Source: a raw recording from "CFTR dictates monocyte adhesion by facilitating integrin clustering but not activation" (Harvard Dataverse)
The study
The authors ask whether and how CFTR, the chloride channel mutated in cystic fibrosis, affects monocyte adhesion through integrins. Flow-chamber recordings were made on three experiment days, with or without the chemokine CCL2 and with 0, 10 or 50 µM CFTR inhibitor.

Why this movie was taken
It is one of many fields recorded to compare these conditions; it was not chosen for what it shows and may be uneventful. This field has CCL2 and 10 µM inhibitor (compound and timing not recorded); nothing is recorded as added during filming. The paper describes a chamber coated with P-selectin and ICAM-1. Monocyte source, shear stress and time since flow began are unknown, and flow direction is not recorded independently of the images. 'Adherence' names the assay, not what each cell does. Greyscale is transmitted light with DIC-like relief; nothing is labelled, so integrins cannot be seen. Dark bands at top and bottom appear to be channel walls. All 30 raw frames are shown, 0.1 s apart (rate inferred), 0 to 2.9 s, without registration or shading correction; about 0.97 µm per pixel (inferred). Cell density differs between fields.

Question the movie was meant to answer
Under flow, with CCL2 and 10 µM CFTR inhibitor, which monocytes stay in place, which move, and how?

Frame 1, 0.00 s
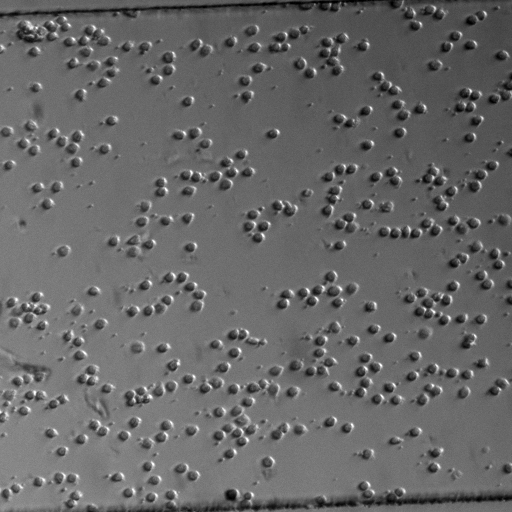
Monocytes under flow are held to the chamber floor by two kinds of bond. P-selectin binds PSGL-1 on the microvilli through fast, short-lived bonds that let a cell tether and roll. ICAM-1 binds the β2 integrins LFA-1 and Mac-1, which hold firmly only once activated. In other leukocyte work, CCL2 acting through the receptor CCR2 triggers that switch within seconds via Rap1, talin and kindlin, turning rolling into arrest. This experiment asks whether blocking the chloride channel CFTR alters that adhesion; integrin state can only be inferred here from how cells move.

At this moment several hundred monocytes already populate the floor between the channel walls, so accumulation began before filming. Most are compact and round, with few obvious flattened or polarised cells, which fits rolling or recent arrest better than established spreading. Many sit in short chains and clusters; this could reflect secondary capture, in which adherent leukocytes snag passing ones, or simply aggregation. A few blurred cells probably lie above the focal plane, perhaps not bound to the coating. The small particles beside many cells may be platelets or cell fragments, but cannot be identified without labels. One frame cannot separate rolling from arrested cells; displacement over the next seconds will.

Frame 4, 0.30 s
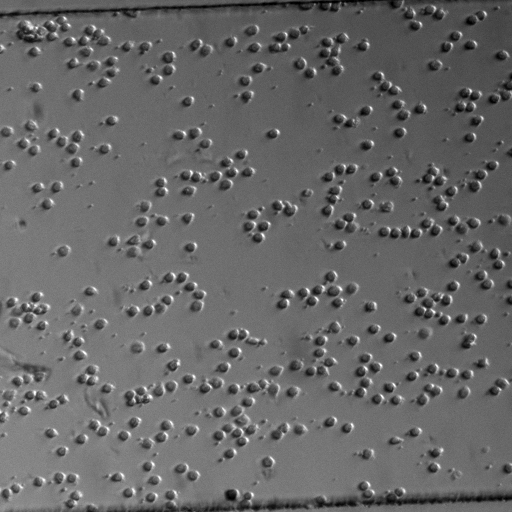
Most monocytes are holding still against the flow, while a small minority creep along the floor. Nearly every cell, including those in chains and clusters, keeps its place over 0.3 s, favouring arrest over rolling for most of them, though a longer pause between steps could look the same. Their hold could come from activated β2 integrins on ICAM-1, as CCL2 would promote, but long-lived P-selectin tethering is not excluded.

At least three monocytes, two lying apart from the clusters and one loosely beside a group, advance a quarter to two-fifths of a cell diameter in the same direction along the channel. Faint small particles drift the same way at roughly 50 µm/s, so this heading is downstream. The cells progress in small steps at about 9–14 µm/s, several times slower than the particles, so they are held back by the floor. This fits rolling as P-selectin–PSGL-1 bonds form ahead and break behind; rotation is not resolved. Active crawling is usually far slower. Without a matched control, CFTR inhibition cannot be credited with this mix.

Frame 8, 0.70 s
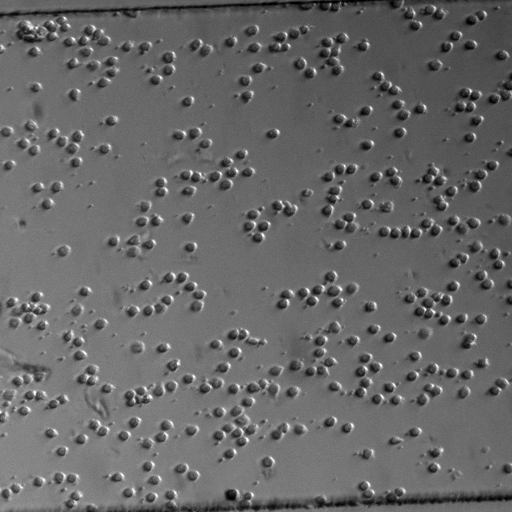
The same three monocytes keep travelling downstream while nearly all the others hold position, so the field still divides into a large stationary group and a few slow movers. The movers differ in pace. The one beside the small group and one of the isolated cells each advance about half a diameter in 0.4 s, near 13 µm/s, while the other isolated cell covers about a third, near 8 µm/s. Because neighbouring cells should feel similar flow, this spread probably reflects how many P-selectin–PSGL-1 bonds, and perhaps partly activated integrins, each cell has engaged, though local disturbance by nearby cells could contribute.

The mover by the group has almost closed the gap to its stationary neighbour. In doing so it has reached small particles that already lay still on the floor ahead of it. They are obstacles on its path rather than marks carried round by the cell, so they say nothing about rotation. None of the three has stopped, so no rolling-to-arrest transition has been seen.

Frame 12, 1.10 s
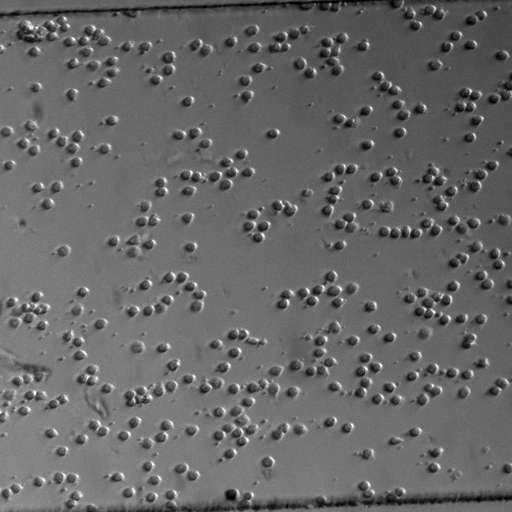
The three rolling candidates are still being carried downstream, but more slowly, while almost every other monocyte stays arrested. Each mover now advances only about a fifth to a quarter of a diameter in 0.4 s, roughly 5–6 µm/s. Their shared slowdown probably has a common cause in the flow, because the free particles drifting past also slow by about a third, from near 70 to about 45 µm/s. A pulse in the perfusion would explain both, although uneven frame timing could mimic it. CCL2-driven activation of β2 integrins therefore need not be invoked for cells that slow only as much as the flow. The isolated cell that had been faster loses more than half its pace, a larger drop than the particles show, so extra bonds may be adding drag there.

The cell beside the group has come almost into contact with its stationary neighbour while passing over the floor particles, so obstruction, shielding from flow or cell–cell contact may also be slowing it. The neighbour has not been displaced, a sign of firmer anchorage. None of the three has clearly arrested, and no stationary cell visibly lets go.

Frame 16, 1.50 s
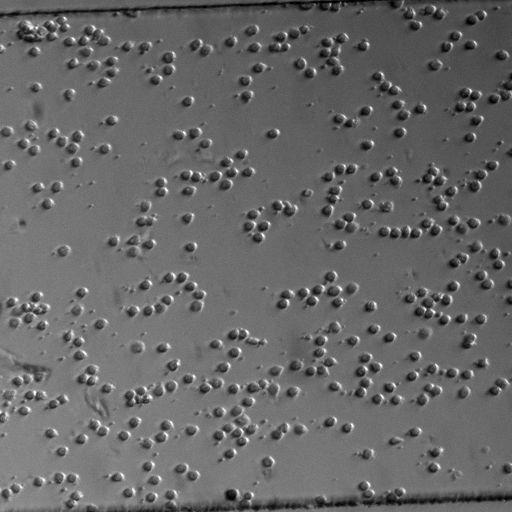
A rolling monocyte has now run into an anchored one, and another mover has nearly stopped. The mover beside the small group advances about a third of a diameter in 0.4 s and begins to overlap its neighbour, which stays put under both flow and contact. That supports firmer anchorage for the neighbour, probably through activated β2 integrins on ICAM-1, although dense P-selectin bonds could also hold it. Whether the pair now stick together, or the mover stops or skirts round, is still open. The floor particles it crossed reappear behind it in their original place, so they do not report rotation.

The isolated cell that had moved fastest now covers less than a tenth of a diameter in 0.4 s, about 2 µm/s. It touches no stationary cell, so its slowing suggests a rise in bonds to the floor, perhaps early β2 integrin engagement, or a long selectin-mediated pause.

The other isolated mover continues at about a quarter of a diameter per 0.4 s, near 7 µm/s. That fits P-selectin rolling and far exceeds monocyte crawling, typically micrometres per minute. Nearly all other cells hold position, and none clearly detaches.

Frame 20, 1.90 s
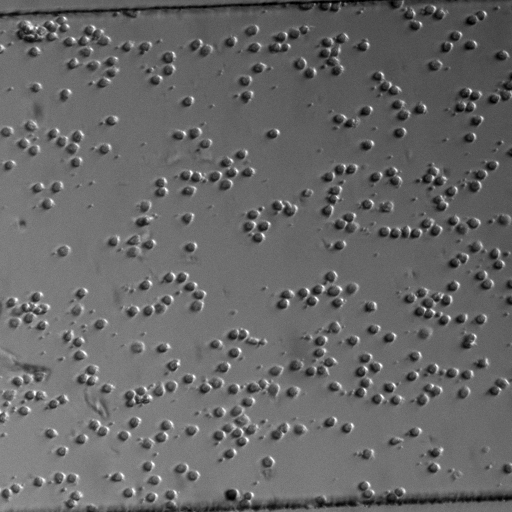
The rolling monocyte beside the small group is pressing further onto its anchored neighbour instead of stopping at first contact. Their outlines now overlap much more, while the neighbour barely moves. The mover may be riding partly over the neighbour, deforming against it or slipping past, which a projected view cannot separate. Either way, the neighbour's bonds, probably including activated β2 integrins on ICAM-1, withstand the added push as well as the flow. Lasting cell–cell adhesion would need the pair to remain together.

The isolated monocyte that had been slowing has now practically stopped, slipping under 0.3 µm in 0.4 s. Meanwhile the free particles speed up again, to about 50 µm/s, so weaker flow cannot explain its halt. This looks like a rolling-to-arrest transition, plausibly with β2 integrins engaging ICAM-1, although a long selectin pause or a sticky spot could do the same.

The other isolated monocyte continues downstream by about a third of a diameter, near 9 µm/s, quickening with the flow as an unarrested roller should. Nearly all other cells remain held, with no clear release.

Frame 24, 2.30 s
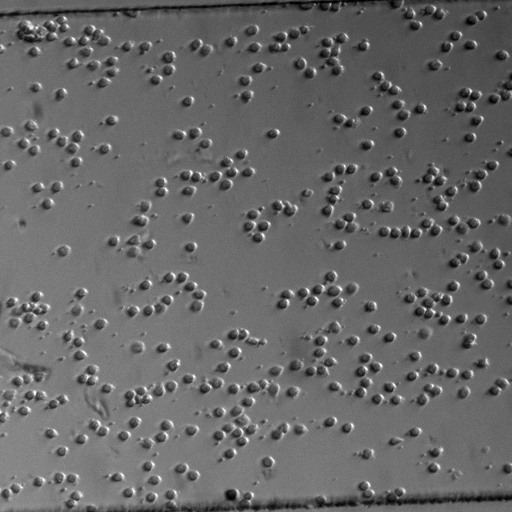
The rolling monocyte by the small group now seems to be climbing over its anchored neighbour. Over 0.3 s the pair's combined outline shortens until the two are almost superimposed, then by 2.30 s it lengthens slightly on the downstream side. Such complete overlap favours riding over the neighbour rather than skirting round it or stopping at first contact, although depth is not resolved. The mover has probably exchanged some floor bonds for weak contact with the other cell, perhaps PSGL-1 with L-selectin, but molecular adhesion between them is a guess. The neighbour stays put, and the particles remain on the floor behind the pair.

The isolated roller advances about two-fifths of a diameter, near 11 µm/s, in fairly even steps. The free particles also drift a little faster, near 57 µm/s, so stronger flow probably drives this modest speed-up, as rapid turnover of P-selectin–PSGL-1 bonds would allow. The monocyte that had stopped stays in place through the same rise in flow, which strengthens the case for arrest. Nearly all other monocytes still hold, with no clear detachment.

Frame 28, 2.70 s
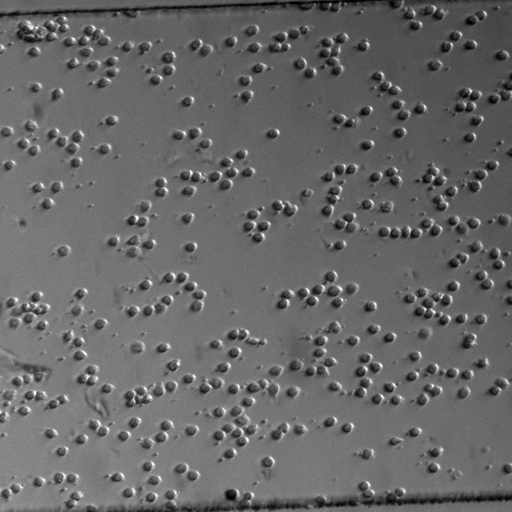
The rolling monocyte has now passed its anchored neighbour and is emerging on the downstream side. The pair, still largely overlapping at 2.30 s, resolves by 2.70 s into two round cells side by side, touching or nearly so. The leading cell advances about two-thirds of a diameter, near 17 µm/s, while the other keeps its place, so the contact has neither stopped the mover nor dislodged the neighbour. Any cell–cell bonds were therefore probably weak or brief, while the neighbour's floor bonds held, plausibly through activated β2 integrins on ICAM-1. Because the outlines merged, an exchange in which the newcomer stayed and the anchored cell was released cannot be excluded, though nearly complete overlap favours climbing over. The leading cell briefly outpaces its earlier rolling, as expected if it came off its neighbour with few floor bonds; whether it has re-formed P-selectin–PSGL-1 bonds is not visible.

The isolated roller continues at about 9 µm/s without arresting, and the monocyte that stopped earlier has not moved again. Nearly all other monocytes remain held, with no clear release.

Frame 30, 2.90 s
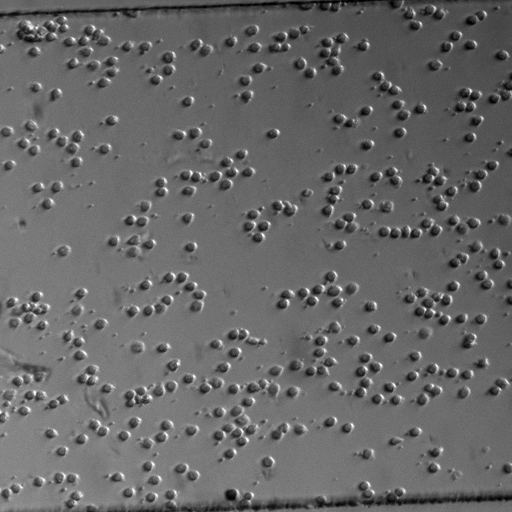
The leading monocyte keeps moving downstream after passing its anchored neighbour, so the encounter neither captured it nor released a cell from that spot. Over 0.2 s it advances about a fifth of a diameter and the pair separates slightly, while the trailing cell stays essentially in place. Its pace has fallen back to about 10 µm/s, close to the isolated roller's 7–8 µm/s, suggesting that it has probably resumed P-selectin–PSGL-1 rolling on the floor. An exchange of positions during the overlap remains possible, but the trailing cell sits where the anchored one began and looks like it.

The isolated roller continues without arresting, and the monocyte that stopped earlier is still held. Nearly all other monocytes have held for 2.9 s, which makes brief tethering pauses less likely and favours firm adhesion, plausibly by CCL2-activated β2 integrins on ICAM-1, although dense P-selectin bonds could contribute.

Most cells stay compact, with no visible spreading or crawling on this short timescale. Firm holding and rolling thus coexist with 10 µM inhibitor present; whether CFTR inhibition shifts their balance requires matched control fields.

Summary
Monocytes resist flow through P-selectin–PSGL-1 bonds, whose rapid turnover permits rolling, and through β2 integrins on ICAM-1, which hold firmly once activated, as CCL2 signalling can cause. Several hundred monocytes were already on the floor at 0.00 s, and nearly all stayed put to 2.90 s, most shifting by less than half a micrometre, compact and without visible spreading. Three clear movers headed downstream, the way small free particles drifted at 35–70 µm/s. One isolated cell rolled, or slid, about 24 µm (roughly 8 µm/s) without stopping, its pace rising and falling with the particles'. Another travelled about 35 µm (12 µm/s on average): it reached an anchored neighbour around 1.1 s, overlapped it by 1.50 s, was almost superimposed at 2.0–2.2 s and emerged beyond it by 2.70 s.

The third moved at about 12 µm/s until 0.70 s, slowed to about 2 µm/s by 1.50 s, and then barely moved through 2.90 s. That is an apparent rolling-to-arrest transition, probably with integrin engagement, although a long selectin-mediated pause is possible.

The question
Partly answered. Nearly all monocytes stay in place, as comparison of 0.00 and 2.90 s shows. Three clearly move: one steadily, one past a stationary neighbour (1.10–2.70 s), and one that decelerates and stops (0.70–1.90 s). Travel several times slower than the free particles fits selectin-supported rolling, but rotation is not resolved. No clear release of a stationary cell is seen. Firm holding, and probably new arrest, therefore occur with CCL2 and 10 µM inhibitor present. In same-day fields without CCL2, a larger share of cells crept: over a third of those tracked in two untreated fields and about an eighth in one with inhibitor, against about 1% here. This agrees with CCL2 promoting arrest, but fields are few and cell density differs. The movie cannot show whether CFTR inhibition reduced or slowed arrest: a CCL2 field without inhibitor was not compared, inhibitor timing is unknown, and many cells may have bound before effective inhibition. Related work reports that CFTR-deficient monocytes activate integrins normally but fail to cluster them [PMC13685610], which cannot be seen here.

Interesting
1. One isolated monocyte slows over about a second and stops without touching a stationary cell. Its slowing begins as the free particles also slow, but it stays put when they speed up again, so a lull in flow may have helped bonds form without explaining the lasting stop. The cause could be integrin activation, or a locally sticky patch or particle on the floor. Track it for longer, block LFA-1, Mac-1 or CCR2, and compare slowing times across inhibitor doses.

2. A moving monocyte passes an anchored one without being captured or dislodging it. Cell–cell bonds were probably weak; I am moderately confident that it climbed over, but the two could have exchanged places. Label cells individually, image in depth, and block L-selectin or PSGL-1.

3. Free particles and the steady roller slow together near 1 s and quicken near 2 s. Pulsing perfusion would do this, and would mean that rolling speed partly reports the pump; uneven frame timing could mimic it. Record time stamps and tracer beads, and express cell speed relative to the beads.

4. Many stationary monocytes sit in chains and clusters. Secondary capture or sheltering from flow could build these, but aggregation or uneven coating could too; confidence is low because assembly preceded filming. Record from the start of flow, test whether the pattern exceeds random spacing, map the coating, and repeat with L-selectin blocked.

